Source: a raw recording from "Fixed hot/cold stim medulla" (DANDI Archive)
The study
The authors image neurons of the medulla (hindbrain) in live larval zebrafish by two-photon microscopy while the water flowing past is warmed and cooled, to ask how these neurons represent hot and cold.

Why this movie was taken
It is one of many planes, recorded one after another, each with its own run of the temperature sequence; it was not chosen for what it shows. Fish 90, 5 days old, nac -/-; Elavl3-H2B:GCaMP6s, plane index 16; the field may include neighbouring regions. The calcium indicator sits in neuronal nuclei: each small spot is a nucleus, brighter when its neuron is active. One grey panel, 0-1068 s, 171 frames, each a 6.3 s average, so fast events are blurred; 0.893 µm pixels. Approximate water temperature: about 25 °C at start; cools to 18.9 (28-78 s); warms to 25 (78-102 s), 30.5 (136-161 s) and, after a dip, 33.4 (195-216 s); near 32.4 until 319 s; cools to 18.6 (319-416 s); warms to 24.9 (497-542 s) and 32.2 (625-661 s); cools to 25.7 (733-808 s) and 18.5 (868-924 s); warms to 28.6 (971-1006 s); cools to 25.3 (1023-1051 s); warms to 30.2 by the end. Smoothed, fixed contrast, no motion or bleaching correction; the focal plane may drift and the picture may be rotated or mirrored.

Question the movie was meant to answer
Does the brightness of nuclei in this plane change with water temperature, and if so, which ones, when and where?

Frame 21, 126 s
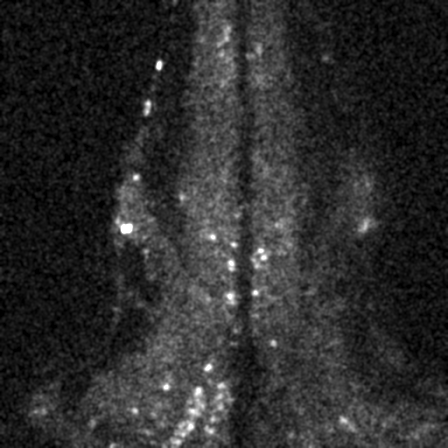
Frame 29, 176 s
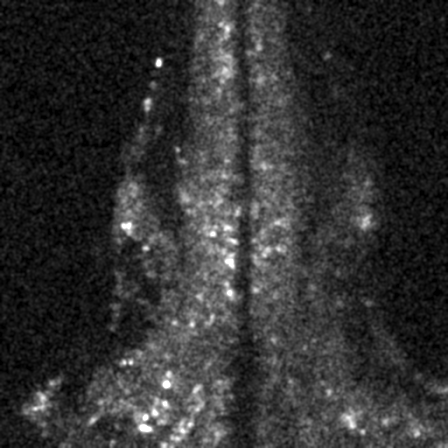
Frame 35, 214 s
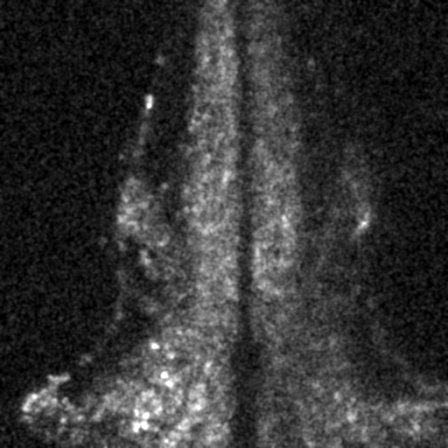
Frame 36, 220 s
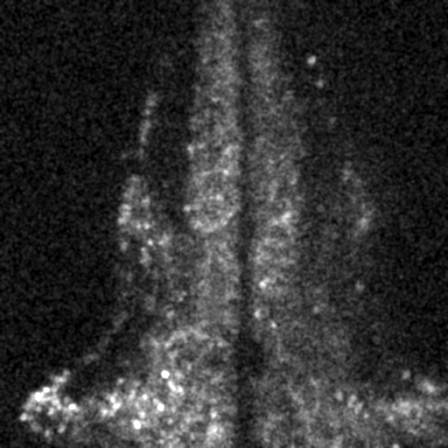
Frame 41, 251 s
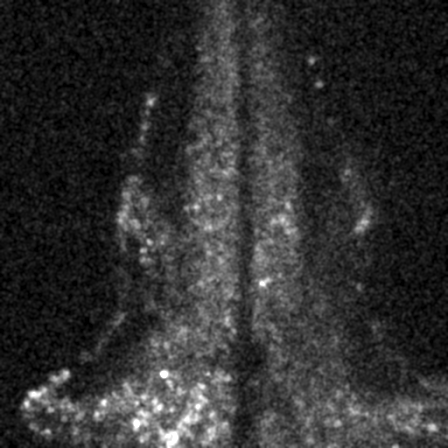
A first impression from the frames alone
The same paramedian cells seem to be recruited again in all three episodes, and are dimly visible beforehand. My summary said single nuclei could not be followed securely. In the close-ups, two bright paramedian spots with nearly constant spacing and place recur at 119-126, 176-182, 565-578 and 1018-1055 s. They are also present but dim at 25-57, 880-911 and 1005 s. Across the midline, a short transverse row appears at 565-609 s and again at 1030-1037 s. Dim before and bright soon after, in place, with similar peripheral landmarks at 1005 and 1018 s, favours firing over cells entering focus. A fixed, repeatedly recruited set would suggest a defined premotor, reticular or arousal population; its identity is a guess.

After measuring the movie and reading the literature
Reappearing hindbrain cells: mostly focus shift, partly firing
Two fish hindbrain cells that seemed to be switched on three times were probably lit most of the time and were carried in and out of focus as the water temperature changed, although some nearby cells probably did brighten on their own, and one of the two cells may go dark in long cold spells.

First, what is missing: no z-stack or second colour, no raw frames, no behaviour, no atlas. The depth gauge used here is made of labelled structures that could themselves be active. One fish was usable.

The first reader proposed that two paramedian spots and a transverse row are the same cells, recruited three times, and that landmarks similar at 1005 and 1018 s favour firing over refocusing. The positions do recur: the two spots keep their x place and a spacing of 31-33 px in most episodes, 28 px in one, and midline spot maps match above nulls.

The argument from landmarks fails. The ratio of two peripheral spots jumps from -0.03 at 1005 s to 0.83 at 1018 s, just as the cells seem to be recruited. A predictor built only from peripheral tissue reaches r=0.80-0.82 for both spots; temperature alone 0.37 and 0.26. In plane 14, recorded separately in the same fish, spots at the same places are lit in 130 and 153 of 171 frames and are not brighter in the episodes. The simplest account is that two usually bright nuclei come into focus. That they are the same nuclei is inferred from position. Thermal z-drift in cooled zebrafish two-photon recordings is already described (PMC8996001). Averaging and smoothing would not make this; the absent motion correction leaves it in.

The row is less clear. At similar depth readings 11 of 13 spots rise more than 1.5-fold from 540-559 to 571-584 s, and 10 of 13 from 1011 to 1049-1055 s, against 32 and 41% of control places. But the spots were chosen partly from those bright frames in the first comparison, the match in depth is approximate, and plane 14 shows the rise in only 6 of 13 each time. Firing mixed with depth is likely, not shown. Its cause, whether warming, movement or arousal, is untested.

One point goes against a pure-depth account of the pair. In plane 14, L1 goes dark within about two frames on both long 18 C plateaus while neighbours stay lit, and in plane 16 it is dark in 11 of 11 roughly depth-matched cold frames. Yet only 13 of its 29 dark frames lie on the plateaus, L2 is also low in 8 of 11 cold frames in plane 16, and return times differ between runs. It is one cell in one fish, picked after looking. Repeated cold plateaus with a z-stack reference would test it.

Identity as a premotor, reticular or arousal population is unsupported. No paper for the dataset was found.

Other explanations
(1) Fixed set firing anew in each episode, pair included: about 12%. For: recurring positions; one-frame step of L1 at 547-553 s. Against: plane 14 shows both lit outside episodes in most frames; depth predictor r about 0.8.
(2) All depth, row included: about 30%. For: every episode coincides with a depth shift; plane 14 does not clearly repeat the row; similarity not fully matched. Against: 11 and 10 of 13 spots rise at similar chain ratio, beyond control places.
(3) Different nuclei each time: about 10%. For: 5 px residual, 28.4 px spacing, match offset at search edge. Against: spacing 31-33 px otherwise; maps match above null.
(4) Processing. Smoothing and 6.3 s averaging blur spots and hide fast events but would not create recurring positions; absent motion correction allows the depth effect. Fixed contrast clips 19-335 pixels in sampled frames, flattening peaks. Fluorescence returns after each episode, against bleaching. As sole cause about 3%.

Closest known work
PMC8996001 (opened) is nearest: two-photon imaging of larval zebrafish hindbrain during gradual cooling; reports z-drift of the plane, attributed to stage expansion (3.45 um per degree C for their 15 cm stage), and warns it can be mistaken for changed firing. Same: temperature-linked z-drift in this kind of preparation. Different: anaesthesia study, cooled stage, no tracked nuclei. Left as new: only the cell-level details here, including the possible cold-silenced nucleus. PMC7318612 (opened, passages): axial motion changes ROI brightness and apparent correlation with running in mouse cortex; same principle, other animal. PMC6134141 (opened, passages): medial glycinergic hindbrain stripe locked to swimming and cerebellar cells shut off by a visual stimulus; no temperature, no evidence of the same cells.

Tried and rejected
Whole-field phase correlation leaves about 5 px of y residual at the midline, so local peak tracking was used. The first tracker had a 4 px cap and hit its edge; repeated with 8 px. The first count of tonic spots (155) counted plateau pixels repeatedly; corrected to 27. The first registration script failed. A search for cold-off nuclei in planes 9 and 10, fish 85 and fish 71 gave weak fluctuating candidates, not depth-corrected. My earlier statement that one row position brightens at the same times in both planes is kept only for that spot (rowR2); the row as a whole does not clearly repeat. Absolute z displacement was not measured, as plane spacing is not given. Atlas identity was not attempted.

